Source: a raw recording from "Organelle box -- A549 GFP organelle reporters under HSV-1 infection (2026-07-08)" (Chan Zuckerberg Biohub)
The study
Live A549 human lung adenocarcinoma cells, each well carrying one GFP-tagged organelle marker, are left uninfected or given mCherry-tagged herpes simplex virus 1 (HSV-1) at MOI 3 and imaged on a spinning-disk confocal.

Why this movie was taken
It is one field from infected well B2, in a collection pairing organelle reporters with label-free phase, virus and nuclear signals; other fields of this marker include uninfected controls (wells A2, D2). It was not chosen for what it shows. Top left: GFP-TOMM20 (mitochondrial outer membrane), a maximum projection that may not span the whole cell depth. Top right: phase reconstructed from brightfield, one plane. Bottom left: the virus's mCherry, which fills infected cells, one plane. Bottom right: Hoechst (DNA), one plane. Seven frames, at 0, 3, 6, 9, 12, 15 and 18 h after virus was added; 0.351 µm per pixel. Contrast is fixed, fluorescence is shown with gamma 0.7, and the brightest parts can saturate. Bleaching, drift and focus are not corrected. Cells can move, divide or detach unseen between frames.

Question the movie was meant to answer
Do the mitochondria, cell shape, nuclei and viral mCherry signal change over 18 h after virus is added and, if so, when and in which cells?

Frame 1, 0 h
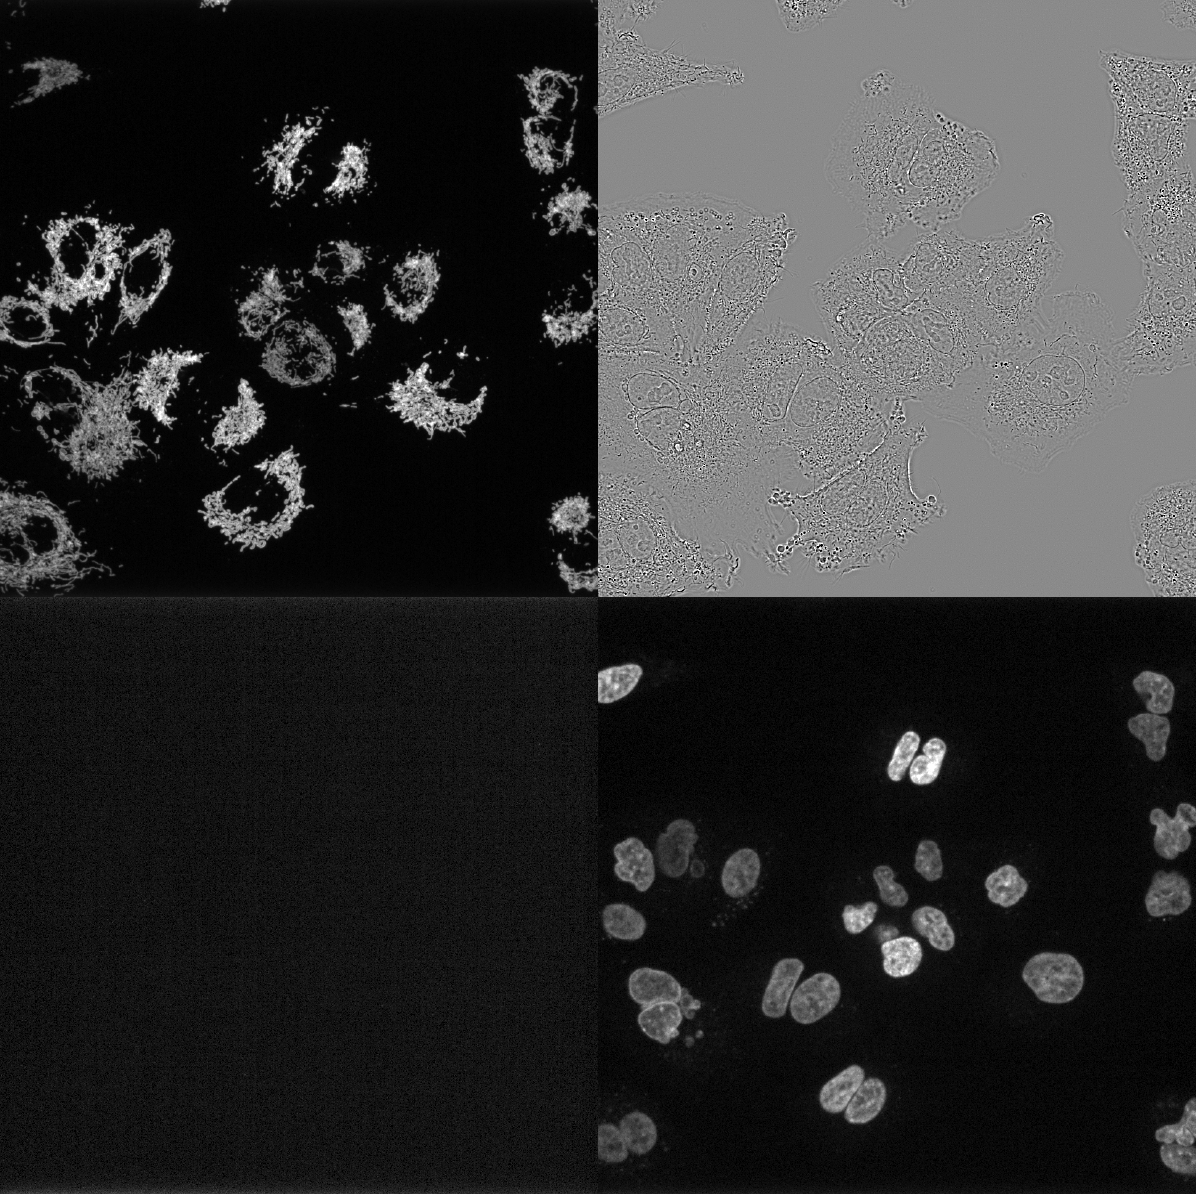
These A549 lung epithelial cells are still in their pre-expression state: mCherry shows only background, so no cell is yet making detectable viral reporter. That doesn't mean virus is absent, because an incoming particle would carry little or no visible mCherry. In other work, HSV-1 fuses with the cell, rides microtubules to a nuclear pore and injects its DNA. The nucleus then becomes the site of viral transcription and genome replication, which pushes host chromatin aside. At MOI 3, about 95% of cells should receive at least one infectious unit if the titre holds for this line, though not in synchrony.

TOMM20, part of the import receptor on the mitochondrial outer membrane, outlines threads and short tubules gathered around nuclei, often as one-sided crescents, with longer filaments reaching outward in the cell at the lower left. This fits a healthy, microtubule-organised network. Phase shows flat, well-spread cells in islands with thin margins and intact borders.

Hoechst shows textured interphase chromatin. Several nuclei are lobed or closely paired, some probably in binucleate cells, and small DNA bodies beside a few look like micronuclei. Such irregularity is common in this cancer line, so misshapen nuclei alone won't later indicate infection.

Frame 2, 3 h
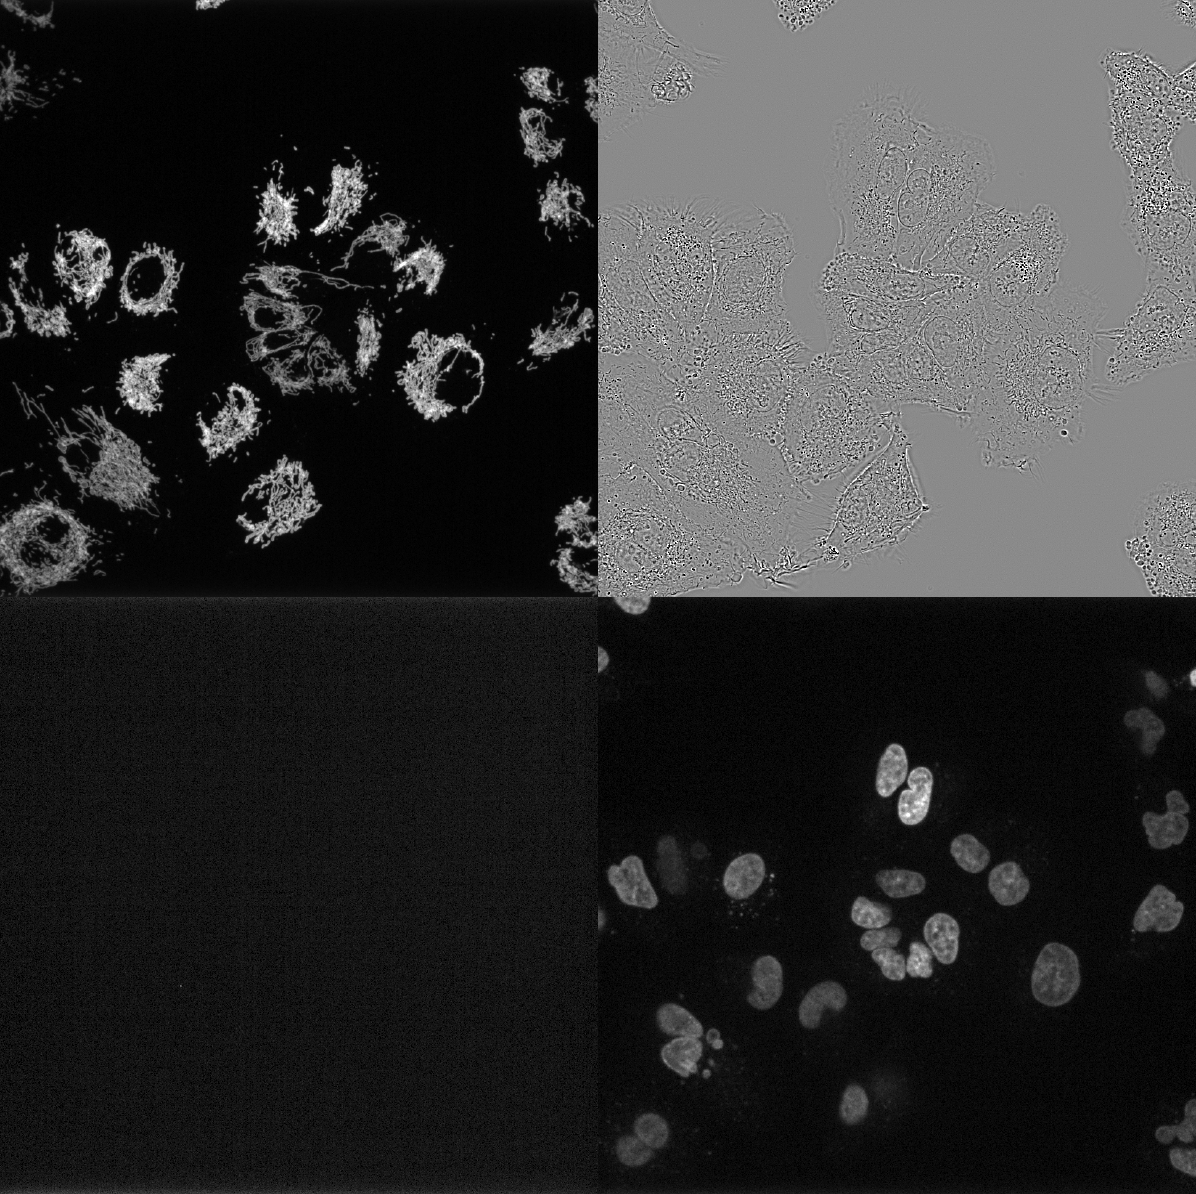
No cell has yet made detectable viral reporter at 3 h, since mCherry is still at background. In other work, HSV-1 immediate-early and early genes are usually active by now, so infection may be under way in some cells while too little mCherry has accumulated to see.

The mitochondrial networks have reorganised but stay healthy-looking. TOMM20 traces longer, better separated tubules in several cells, most clearly in the central cluster. Uninfected fields show a similar small rise in network connection over these three hours, so this probably reflects spreading or recovery from handling rather than the virus.

In the central cluster, a cell with a rounded shell of short mitochondria and a bright nucleus has given way to thin networks around two smaller, adjacent nuclei. It probably divided unseen, though crowding and migration make this uncertain.

The lowest cell has drawn in to a compact shape, but the island stays attached and motile, and cells still cover about the same share of the field as at 0 h. Nuclei keep their textured chromatin, with no sign of viral remodelling.

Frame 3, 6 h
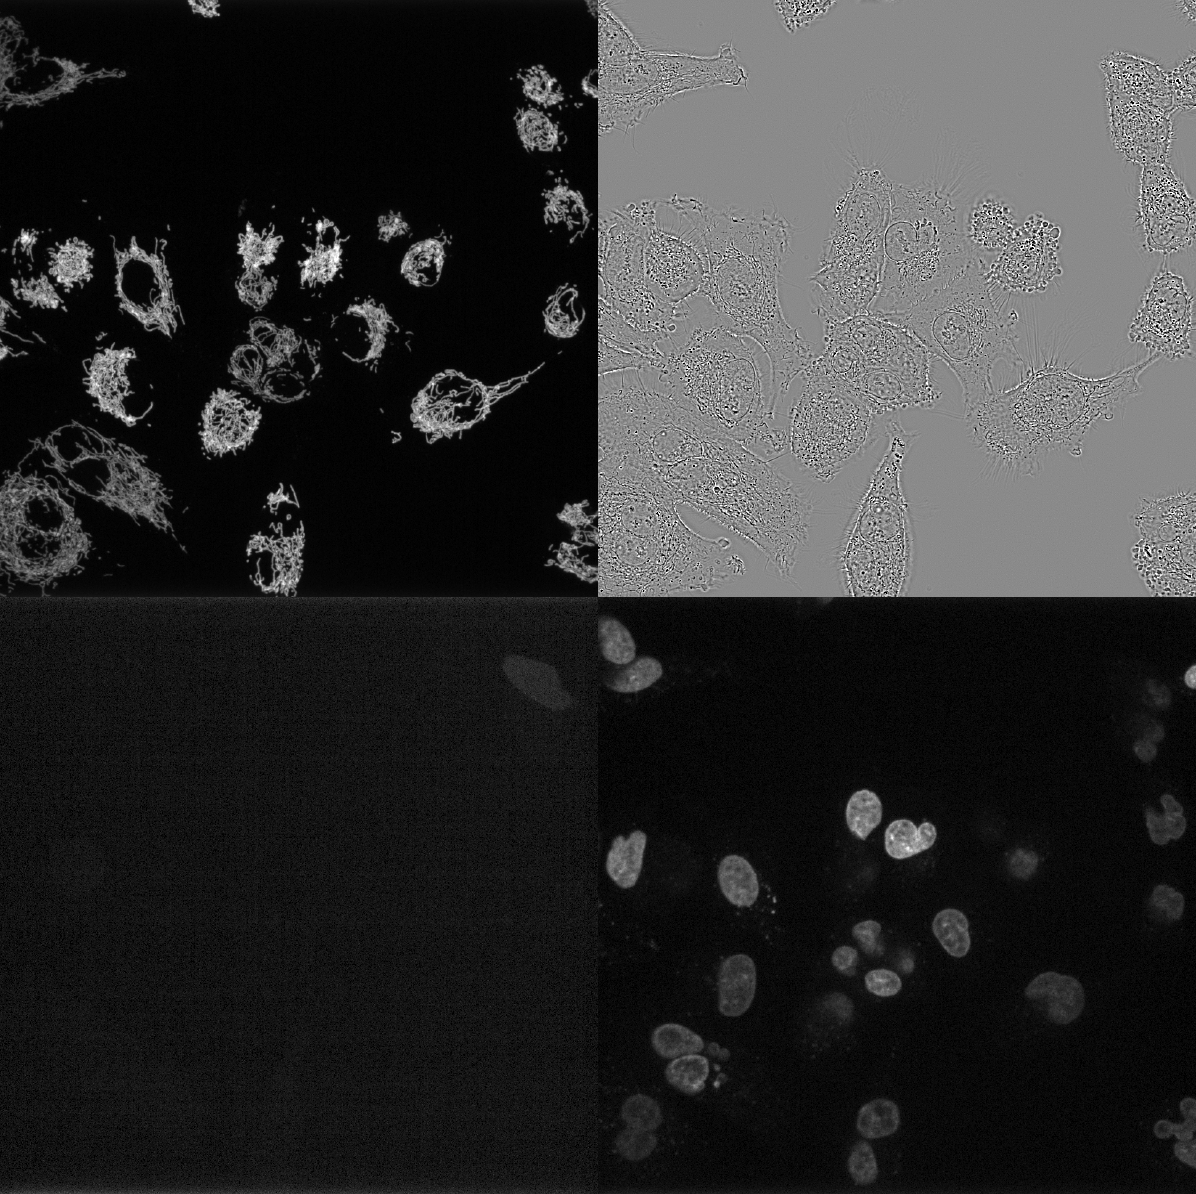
Viral gene expression first becomes visible between 3 and 6 h. The upper cell of the right-hand chain is dimly and evenly filled with mCherry, while the next chain cell and the left-hand cell carry a barely detectable trace, roughly a seventh as strong. At MOI 3 this spread probably reflects how many genomes reached each nucleus and how quickly they were transcribed; onset varies by hours even in deliberately synchronised cultures (PMC5671993).

The cells have also begun to pull in. The large cell at the island's right edge has narrowed and extended a process with mitochondria aligned along it, probably on microtubules; the lowest cell has tapered, and gaps open between neighbours. Uninfected fields spread over the same hours, so simple migration is unlikely to explain the loss of cover. Since most retracting cells lack clear reporter, early infection or a response to the inoculum could drive it.

Two cells that have left the island, and the lower cell of the right-hand chain, are covered in membrane blebs. Uninfected A549 clusters bleb too, so this isn't specific to virus.

Mitochondria remain tubular, with no general fragmentation. The brightest cell's nucleus is too far out of focus to judge.

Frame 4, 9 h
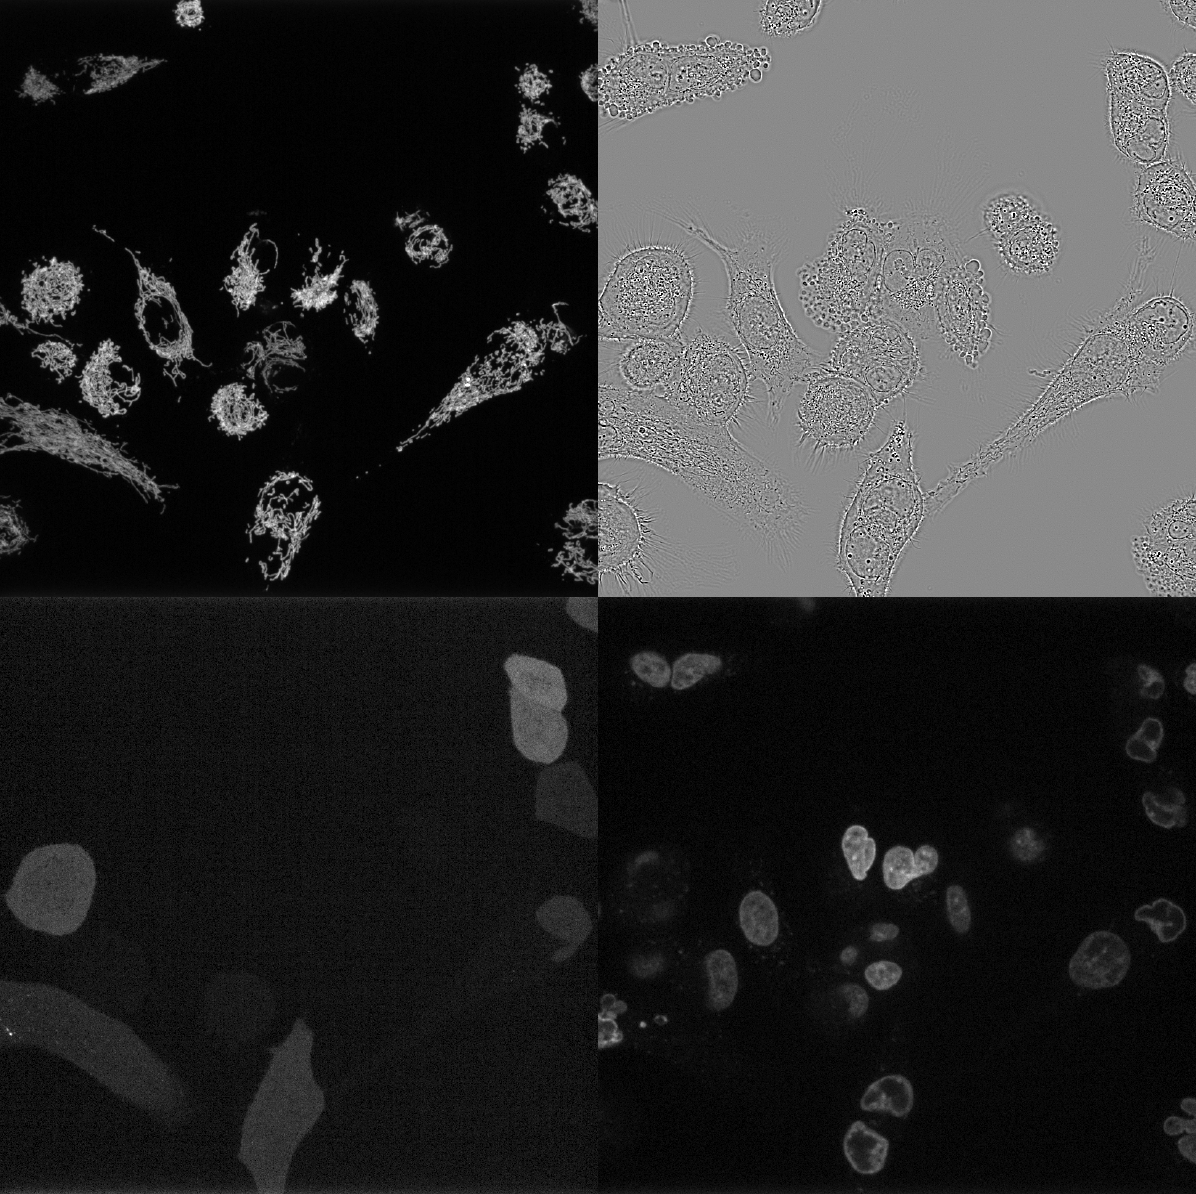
Viral gene expression has become visible across much of the field between 6 and 9 h. mCherry now fills the upper pair of the right-hand chain most strongly, followed by the large left-hand cell, with weaker signal in the lowest cell, the long lower-left cell and others along the right edge, and a trace in the round island cell.

Nuclei in several expressing cells have changed with it. The two in the lowest cell were textured at 6 h, but Hoechst now marks thin rims around dim interiors, as it does in the right-hand group. This probably reflects viral replication compartments pushing host chromatin to the envelope; in other cells those compartments grow about tenfold between 6 and 11.5 h (PMC6832731). Central mCherry-negative nuclei remain filled and textured.

Retraction is now field-wide: cells cover about 47% of the field, down from 58% at 3 h. The left-hand cell has rounded, the lower-left corner cell has shrunk behind a fringe of retraction fibres though still mCherry-negative, and the large right-hand cell trails a long process. Blebs cover the upper-left cell with its two nuclei and the edges of the central island, all without clear reporter, so shape change doesn't wait for visible mCherry.

TOMM20 shows no collapse: the lowest cell keeps tubules around its nuclei, and the long cell keeps aligned filaments.

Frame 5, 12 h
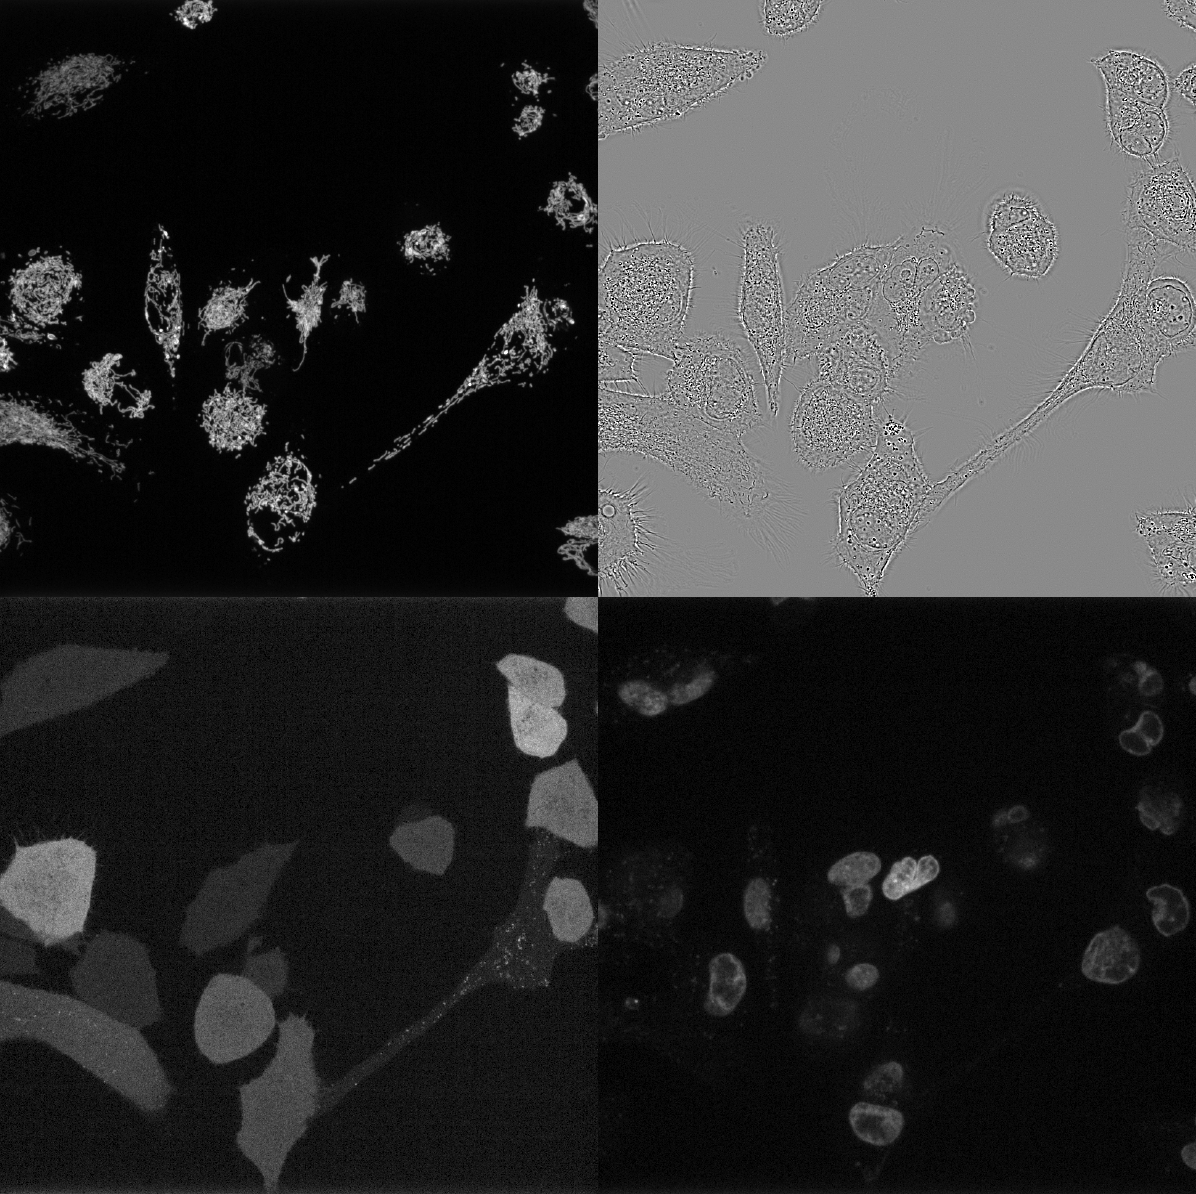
Viral gene expression has spread to most cells and deepened in those already expressing. mCherry newly fills the upper-left cell, the left part of the central island and, unequally, both members of the isolated round pair, and is brighter in the left-hand cell and right-hand chain. The large right-hand cell is weakly filled but now carries many bright mCherry puncta. The spindle cell and the island's right part remain near background.

Blebs have gone from the upper-left cell and the island's left side, so blebbing there was reversible rather than terminal; the island's rightmost cell still blebs and is still mCherry-negative. The blebbing cells that recovered have become positive, so early infection may briefly raise cortical contractility, but uninfected A549 cells can bleb as well. The left-hand cell and the corner cell are edged with retraction fibres.

Chromatin remodelling continues: the nucleus left of the spindle cell, filled at 9 h, now has a Hoechst rim around a dim interior as its reporter rises.

TOMM20 shows shorter, more separated mitochondria in the long lower-left cell, probably from a shift toward fission, while those in the large right-hand cell have moved into its process as separate segments. The mCherry-negative spindle cell also has bright, beaded pieces, so undetected infection or general stress could contribute.

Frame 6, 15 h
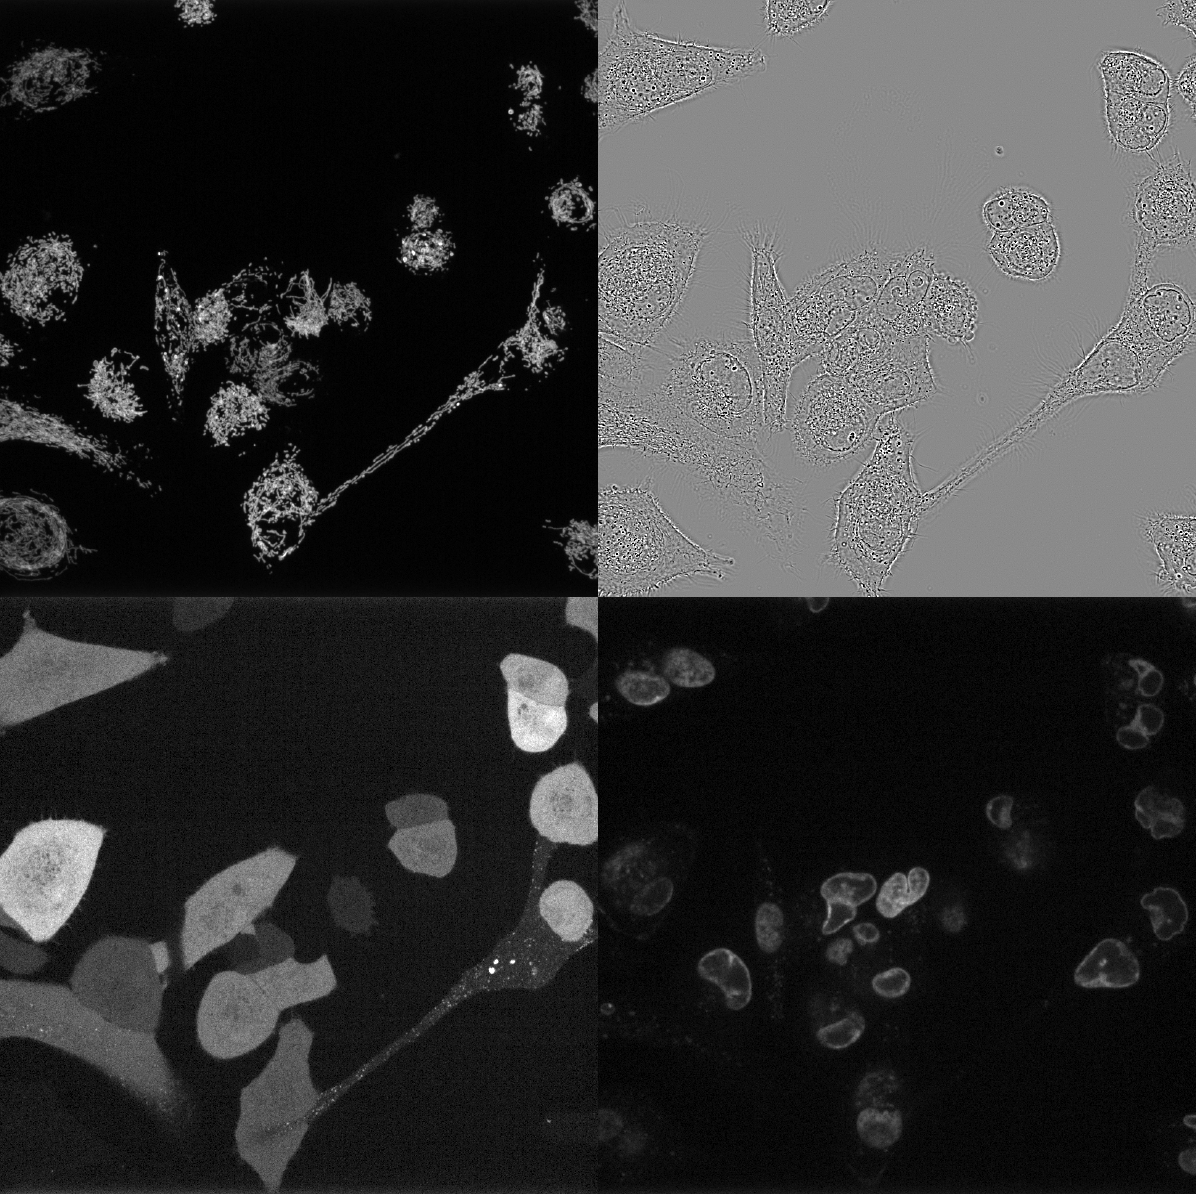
Most cells are now deep in viral gene expression. mCherry has risen sharply in the left-hand and upper-left cells and the left part of the central island. It has reached new island cells and brightened in both members of the isolated pair, while the spindle cell stays near background with a filled, textured nucleus.

Chromatin remodelling advances alongside: the island's upper-left nucleus, filled at 12 h, now has a Hoechst rim and dim interior, probably as replication compartments expand. The large right-hand cell's nucleus does the same despite weak diffuse mCherry, so reporter level is a poor gauge of nuclear stage. Such rimmed nuclei are rare in uninfected fields. Its enlarging mCherry puncta could be lysosomal or aggregated protein.

Mitochondria now differ from cell to cell. The long lower-left cell's filaments have shortened to rods, and the spindle cell's network has broken into small pieces. The large right-hand cell has long parallel filaments along its process, and strong expressers hold dense, short mitochondria around their nuclei. The lower-left corner cell, barely mCherry-positive, has respread and has long curving tubules.

The left-hand cell has also spread again, so retraction can partly reverse, and total cell cover has stopped falling. No infected cell has visibly lysed.

